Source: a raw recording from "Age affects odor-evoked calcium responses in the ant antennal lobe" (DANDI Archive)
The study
The authors image calcium in the antennal lobe of living clonal raider ants (Ooceraea biroi) given general odorants, alarm pheromones or solvent, to ask whether odour coding differs between young, nurse-like ants (about two weeks old) and older, forager-like ants (about two months old).

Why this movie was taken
It is one of many recordings across ants, ages and stimuli. This 15-day-old worker got paraffin oil alone, the solvent control, triggered from 2.4 to 7.4 s. GCaMP6s, in Orco-positive olfactory sensory axons in the glomeruli, brightens when calcium rises. Right antennal lobe; up is lateral, right is anterior. Two-photon volumes 1.21 s apart, 40 frames, 0 to 47.18 s; 0.385 µm per pixel. Top row: mean of 4 planes 25-70 µm deep; bottom row: mean of 4 planes 85-130 µm deep; glomeruli outside these planes are missed. Left: fluorescence, with separate contrast for each row. Right: change from the mean of the first 3 volumes (dark grey none, brighter a rise, black a fall). Planes were aligned in x and y only; depth motion and bleaching are uncorrected, and depth shifts can cause flicker or bright and dark mottling.

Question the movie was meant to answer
Does glomerular calcium change when the solvent alone is given, and if so when and where?

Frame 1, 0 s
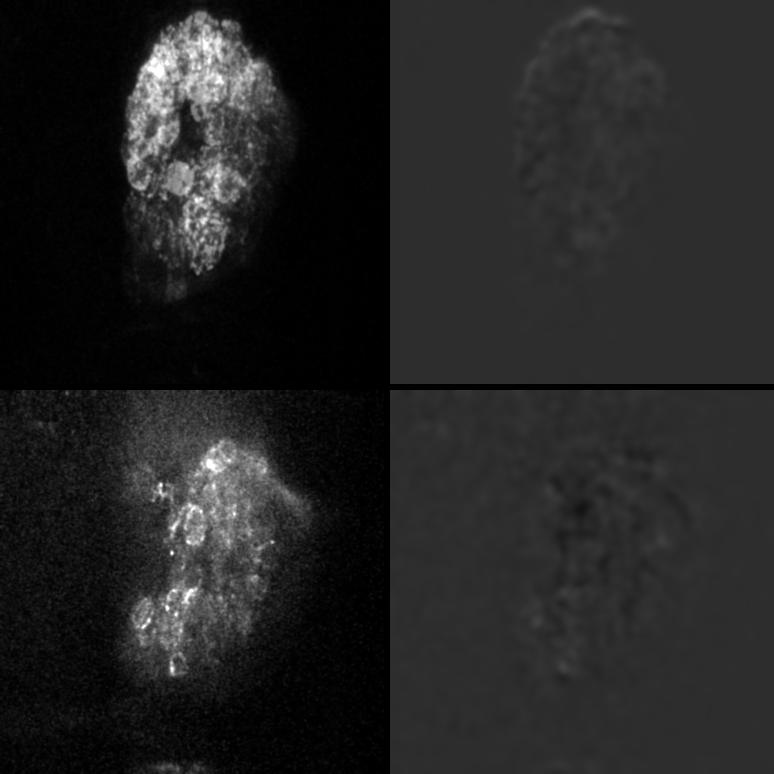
The olfactory sensory axons of this worker are at rest, about 2.4 s before paraffin oil is delivered. Their cell bodies lie in the antenna, where odorant receptors paired with Orco form odour-gated cation channels. From work in insects generally, neurons sharing a receptor converge on the same glomerulus, and arriving spikes open calcium channels in their terminals, releasing transmitter onto projection neurons and local interneurons. GCaMP6s reports that presynaptic calcium, not the activity of the downstream neurons.

The superficial planes show tightly packed glomeruli, densest laterally, around a dark core that probably holds unlabelled processes or another unlabelled structure. Several medial glomeruli stand apart. Deeper, some glomeruli appear as bright rims around dim centres, as expected if sensory terminals occupy the outer shell and other neurons fill the core. Resting brightness reflects sensor amount, axon density and depth as well as calcium, so brighter glomeruli are not necessarily more active.

The change maps are nearly flat, with faint mottling and edge lines that follow tissue structure and fit slight movement better than firing. This volume also contributes to its own baseline. The test is whether solvent, or the airflow carrying it, raises or lowers calcium in particular glomeruli.

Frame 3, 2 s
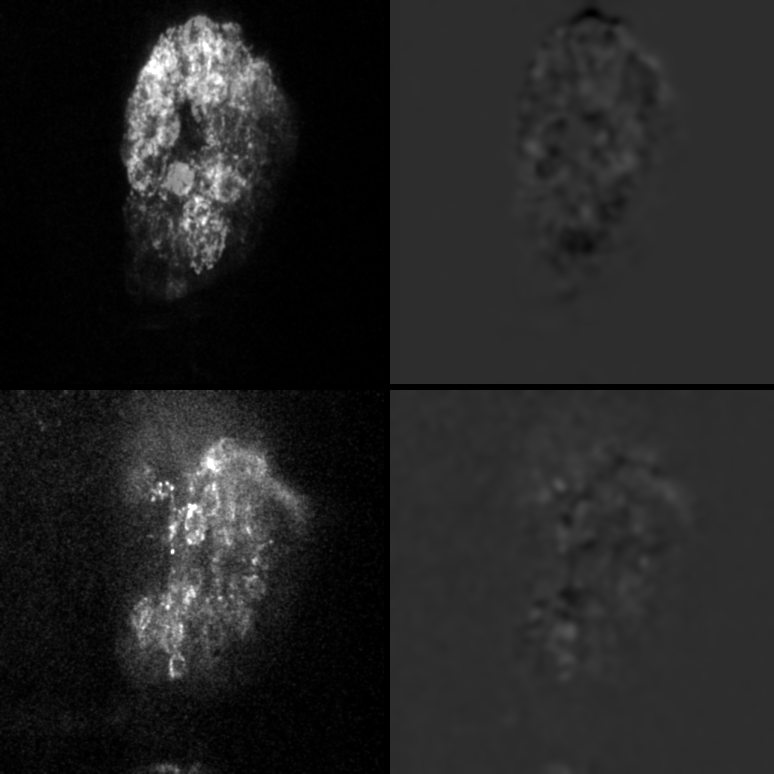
The sensory axons show no convincing calcium response up to the moment the solvent is triggered. This volume falls almost exactly at trigger time, so paraffin oil vapour has probably had little or no time to reach the antenna and drive receptor neurons.

The antennal lobe itself seems to be moving slightly. In the deep planes, the most medial rimmed glomerulus nearly loses its ring at 1 s and regains it at 2 s, and neighbouring rims change outline, as when different slices through the shell of terminals come into view. The medial superficial glomerulus goes from slightly bright to dark while deep medial patches do the reverse. Haemolymph pulsation or muscle contraction may be shifting the brain in depth. Spontaneous firing cannot be excluded, but it should brighten whole glomeruli without reshaping them.

These three volumes form the baseline, so their rises and falls must cancel; their mottling gives a rough lower bound on the flicker a real response must exceed.

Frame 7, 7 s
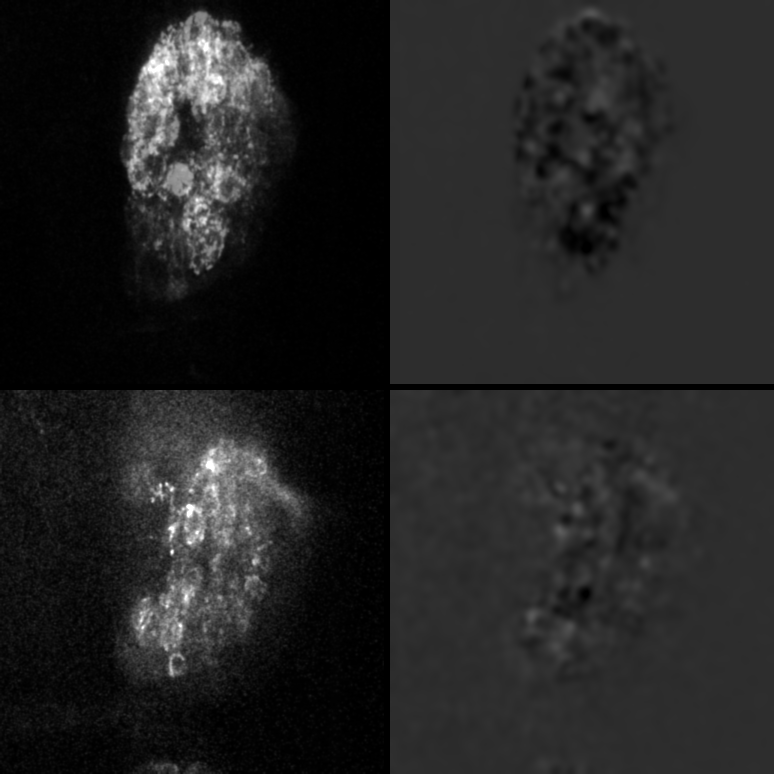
The sensory axons give no clear solvent response through almost the whole pulse, which ends just after this volume, but the deep planes do brighten during it. GCaMP6s normally reports a strong spike burst within a volume or two, so this rise deserves attention. One deep medial glomerulus about 10 µm wide peaks near 24% above baseline at 5 s and stays 10-15% up at 6-7 s. It had already climbed from 14% below to 14% above baseline between 1 and 2 s, before vapour could act, and its rimmed medial neighbour and the mid-lobe glomerulus peak at 5 s with it. Lobe movement explains most of this; the peak leaves room for a small, brief calcium rise.

Superficially, fluorescence falls in patches, most strongly in the medial glomerulus and its anterior neighbours. That glomerulus was already dark at 2 s, recovered at 4 s and dimmed again from 5 s, in a layout close to the pre-solvent one, so the lobe is probably revisiting a displaced depth. Averaged over the superficial lobe the loss is only about 5%, which bleaching could supply. Reduced spontaneous firing cannot be excluded.

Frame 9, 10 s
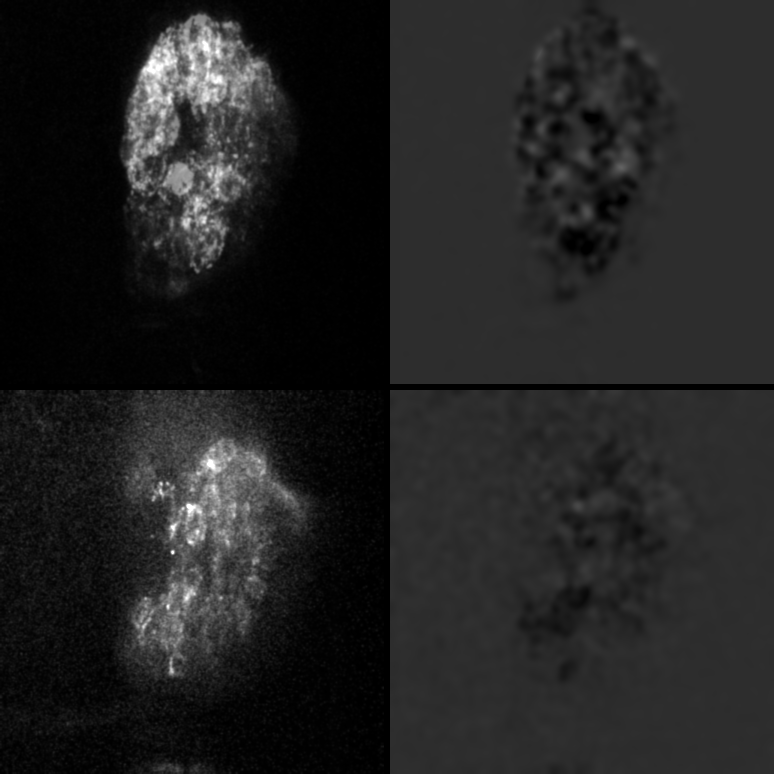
The sensory axons show no convincing calcium rise at solvent offset, about 2.3 s after the pulse ended. Some insect receptor neurons fire or rebound when an odour stops, and GCaMP6s should have begun to report a strong burst by now, but no glomerulus brightens as a whole.

The superficial medial glomerulus partly recovers at 8 s and is dark again at 10 s, so its dimming fluctuates rather than following the pulse. In the deep planes, bright and dark patches still lie side by side at 8 s; one volume later the medial bright patches are gone and weak dimming spreads across several glomeruli. The most medial deep glomerulus meanwhile loses much of its open rim, leaving a short, fainter strand.

Lower calcium alone should not reshape that rim, so the lobe has probably shifted in depth again. Bleaching may add to the dimming but is usually too gradual for this step. A modest drop in spontaneous firing remains possible.

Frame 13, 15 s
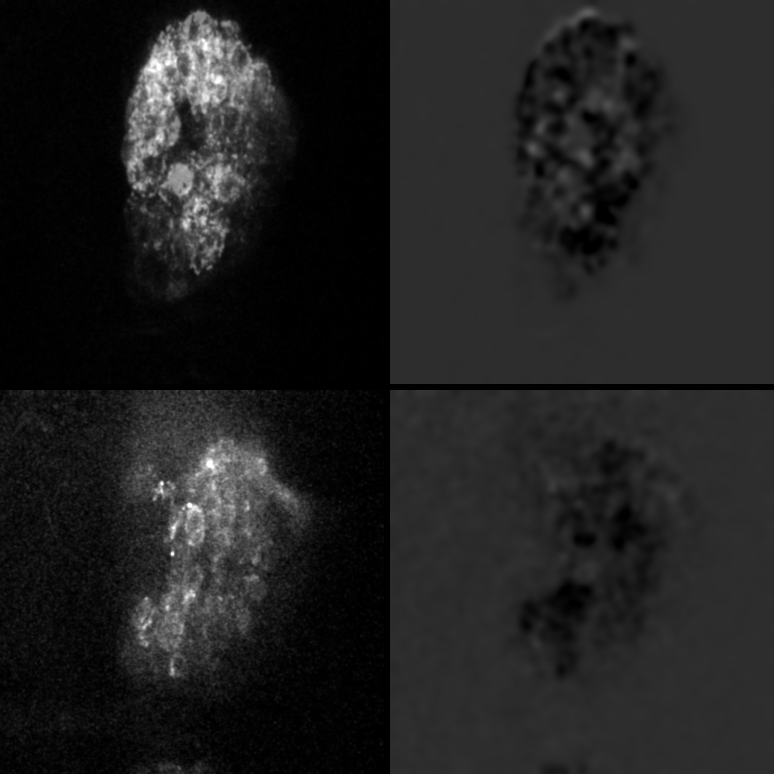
The sensory axons still show no sustained calcium rise up to 7.1 s after the pulse, so a late excitatory response to the solvent looks unlikely in these planes. Superficially, the patchy pattern flattens at 12 s, but the lobe does not recover: it is about 7% below baseline on average, much as at 10 s, and the loss is simply more even. Patches return at 13 s and the mean loss reaches about 9% at 15 s. Two processes therefore seem to be superimposed: depth movement, which makes patches come and go, and a slower lobe-wide loss, probably bleaching, though slightly lower resting calcium would look the same.

The deep planes also lose signal in a step, about 13% on average at 15 s. A compact medial group grows steadily dimmer, from about 13 to 23% below baseline, and the loss spreads to more anterior glomeruli. A deep glomerulus midway along the lobe now shows a more complete rim around a dim core, so a different slice of terminals is in view. Depth movement, perhaps uneven across the lobe, remains the likelier explanation of the step.

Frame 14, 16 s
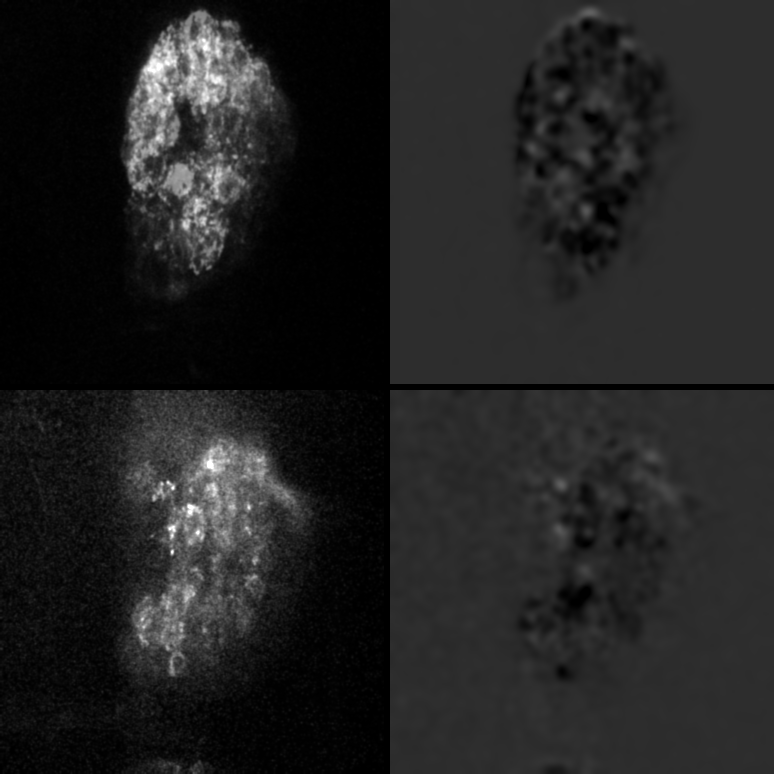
The sensory axons show no calcium response about 8 s after the pulse, and the deep dimming that spread by 15 s is already partly reversing. Loss weakens across the most medial glomeruli and the anterior ones, although a compact medial patch stays dark. This weakens the idea of a slow, progressive fall in resting calcium there.

Glomerular outlines change along with brightness. The mid-lobe deep glomerulus, nearly a complete ring at 15 s, breaks into separate bright clusters of terminals, while the most medial one regains a small closed rim. Weak rises appear as small spots along the posterior margin beside dark patches, not as whole glomeruli lighting up, so a different slice of terminals is probably in view.

The superficial axons keep nearly the same dimming pattern. Superficial and deep planes are scanned at different moments within a volume, so a brief movement could affect only the deep set; uneven tissue motion is another possibility.

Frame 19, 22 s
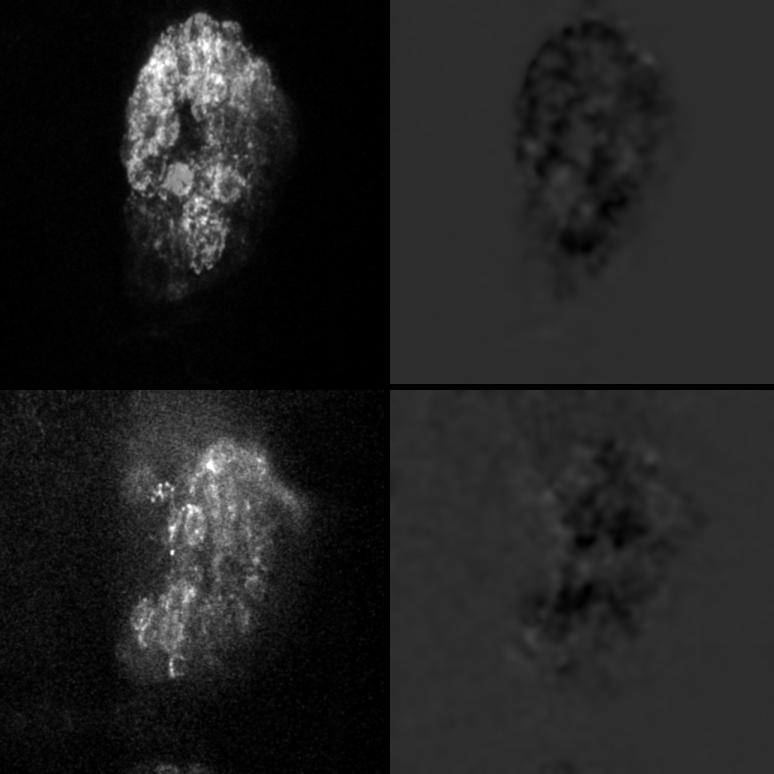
The sensory axons remain without an excitatory response about 14 s after the pulse: no glomerulus brightens as a unit. The superficial patches are strong at 18-19 s and flatten at 21-22 s, yet the lobe's average loss does not ease with them and instead deepens slightly, from about 6 to 9%. Patchiness that comes and goes fits the lobe moving in and out of its baseline depth; the underlying even loss fits bleaching, with a small fall in resting calcium as the alternative. Neither is timed to the solvent.

In the deep planes, the compact medial loss is strongest near 17 s, about 25%, then softens slightly as weaker dimming extends anteriorly and into the mid-lobe glomeruli. Meanwhile the mid-lobe glomerulus changes from scattered clusters of terminals back to a nearly complete rim, and the most medial rim opens into a hook. A fuller mid-lobe rim with wider deep dimming also appeared at 15 s, though the loss was greater then, which supports a recurring depth shift.

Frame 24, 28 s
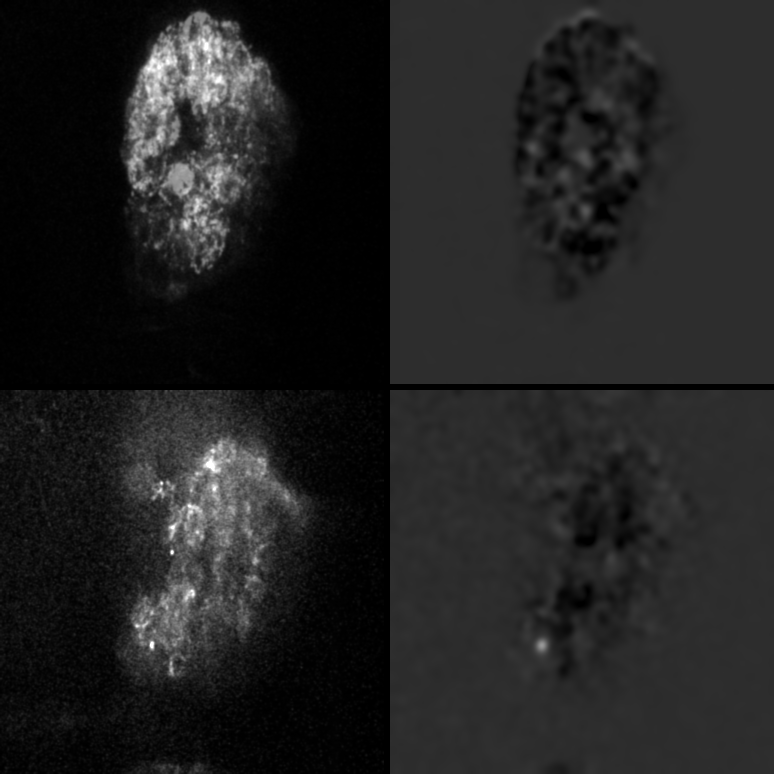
The sensory axons still give no glomerulus-wide calcium response that can be tied to the solvent, about 20 s after the pulse. Superficial patchiness now alternates almost volume by volume, weaker at 22, 24 and 27 s and stronger at 23, 25 and 28 s, while the average loss stays near 6-9%. At 28 s the rimmed glomerulus just anterior to the solid, bright medial one also loses its clear rim. Shape and patchiness changing together fit a repeated depth shift, perhaps from haemolymph pumping or muscle contraction; sampling every 1.21 s could make a faster rhythm look like this.

At 25 s the deep medial glomerulus that peaked during the pulse brightens again by about 20% of its baseline within one volume, then fades over the next two. A swing this large with no stimulus strengthens the case that movement drove most of the earlier rise.

The compact deep medial loss is darkest around 24-27 s. At 28 s a spot about 2.5 µm across brightens sharply at the posterior edge of the medial glomeruli: a bright terminal cluster moving into view, or a spontaneous calcium rise in a few terminals. Neither its lateness nor its size suggests a solvent response.

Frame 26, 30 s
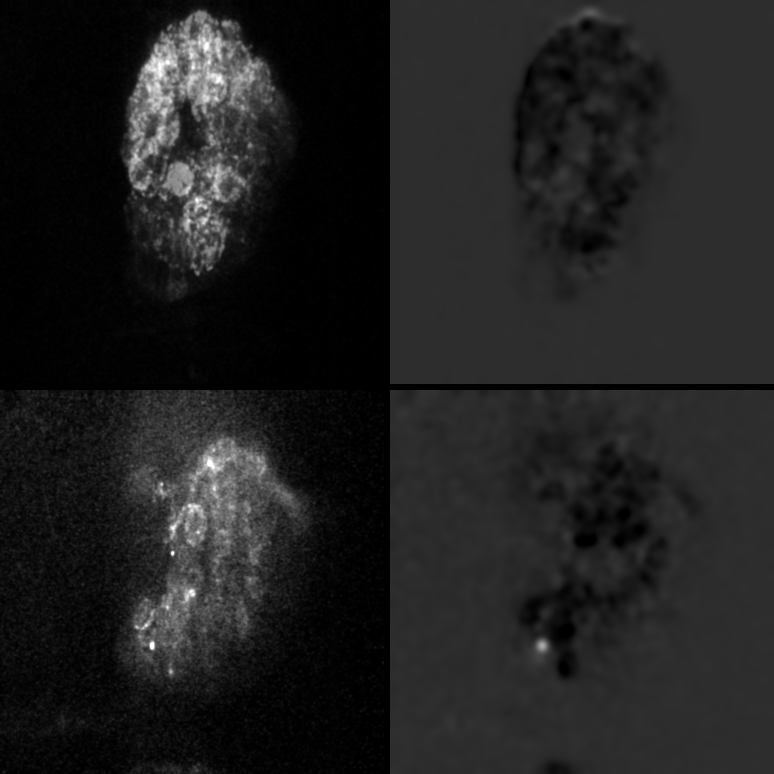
The sensory axons still show no glomerulus-wide calcium rise about 23 s after the pulse, but the tiny bright spot behind the medial glomeruli persists for three volumes, in the same place and at the same size. A sustained calcium rise in a few terminals is possible. So is a bright terminal cluster, particle or fibre held in view by the changed depth, because the spot strengthens slightly while the deep lobe moves progressively away from its starting appearance. A solvent response should recruit much more of a glomerulus.

The deep loss deepens stepwise over the same volumes, from about 8 to 14% on average, reaching the most medial glomeruli and an arc through the anterior lobe. The mid-lobe glomerulus goes from clustered terminals to a nearly complete rim, and the most medial rim shrinks to a point, as it did at 1 s before any solvent. Superficially, the patches smooth out at 29 s but the average loss does not ease, standing near 9% and then 11% at 30 s, which fits bleaching beneath the movement. Recurrent lobe movement still best explains the changing outlines.

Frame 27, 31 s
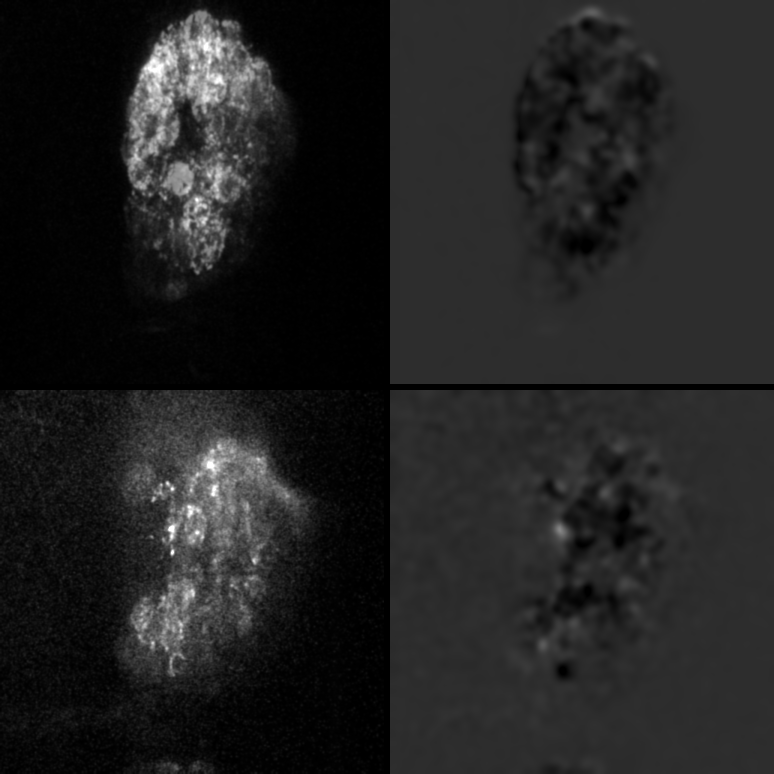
The sensory axons still show no calcium rise attributable to the solvent about 24 s after the pulse, and the lobe appears to have shifted in depth again within one volume. The deep medial glomerulus that peaked during the pulse jumps from about 24% below baseline to 7% above it, a swing larger than any it made near the solvent. The deep lobe's average loss shrinks from 14 to 5%, and the mid-lobe glomerulus breaks from a nearly complete rim into clusters of terminals while the most medial point opens back into a hook. This reverses the pairing of fuller rim and wider loss seen at 15 and 30 s.

The tiny spot behind the medial glomeruli fades sharply as these outlines change. A small bright structure leaving the imaged planes is therefore likelier than a calcium rise ending by coincidence at that moment, though calcium decay cannot be excluded. A new bright patch beside the mid-lobe glomerulus matches terminal clusters that have probably come into view. Superficially, the mottling strengthens again, especially posteriorly, without following glomerular borders.

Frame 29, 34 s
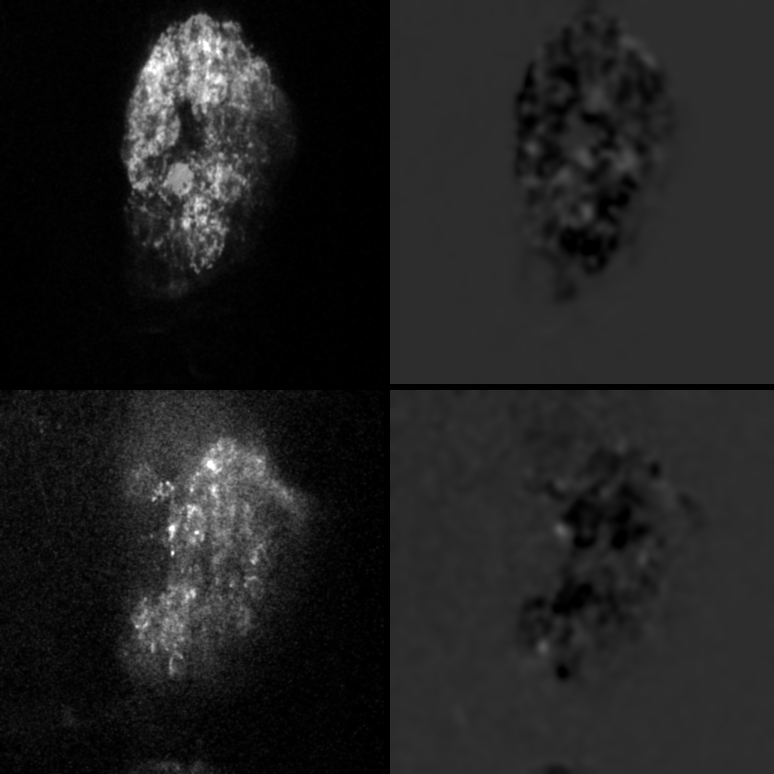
The sensory axons still show no glomerulus-wide calcium rise about 26 s after the pulse, and the lobe probably keeps shifting in depth. Superficial dimming strengthens by 34 s, most in the medial glomeruli and their anterior neighbours, while the rimmed glomerulus beside the solid medial one loses its outline, as it did at 28 s. The solid glomerulus does not dim with them. Its flat signal fluctuates far less than equally bright tissue, so the recording has probably reached its ceiling there; calcium could rise or fall in those axons without being seen.

In the deep planes, the tiny spot behind the medial glomeruli brightens again at 33 s, then fades at 34 s. The most medial rim partly closes at 33 s, then reopens. Changing together favours a small bright structure moving through the imaged depth, though repeated calcium rises in a few terminals remain possible. The medial and mid-lobe losses then deepen beside small residual bright patches, so a drop in spontaneous firing could contribute but is not needed to explain this pattern.

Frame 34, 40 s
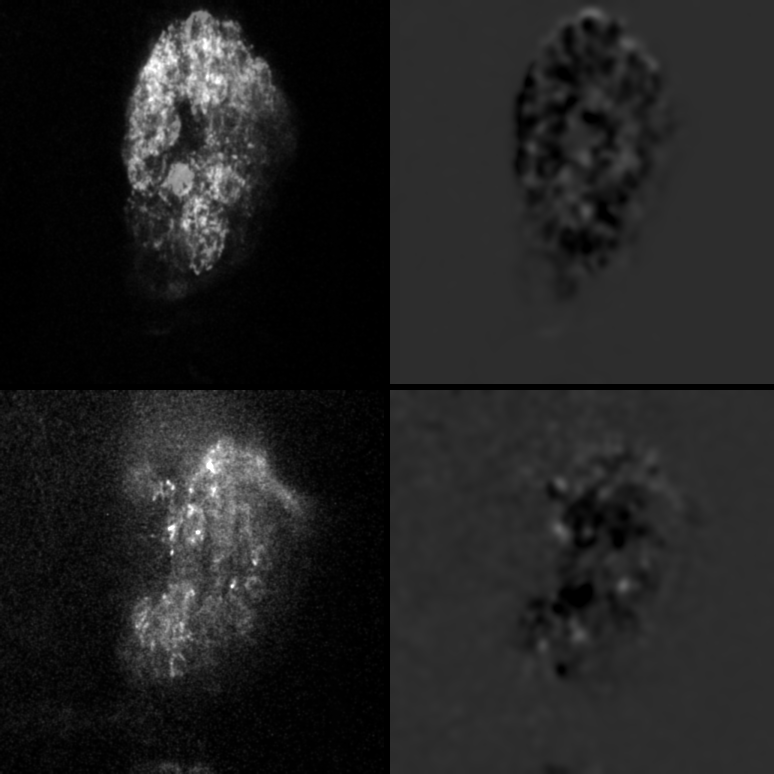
The sensory axons still show no glomerulus-wide calcium rise about 33 s after the pulse, and the deep planes have settled into a steadier pattern. The mid-lobe and medial losses stay in nearly the same places from 34 to 40 s, softening at 36 s. This looks more like a lasting depth offset with smaller movements on top than the full swings seen earlier. Bleaching or lower spontaneous firing could add to the loss, but small bright patches persist right beside the dark ones.

One of these, a spot on the anterior side of the medial glomeruli, matches a compact bright point among the terminals, strengthens by 38 s and remains at 40 s. It could be spontaneous calcium in a few terminals, but a terminal cluster brought into the imaged depth is likelier, since the most medial rim opens into a strand by 40 s. Superficial dimming still waxes and wanes, and the rimmed glomerulus regains its outline at 40 s.

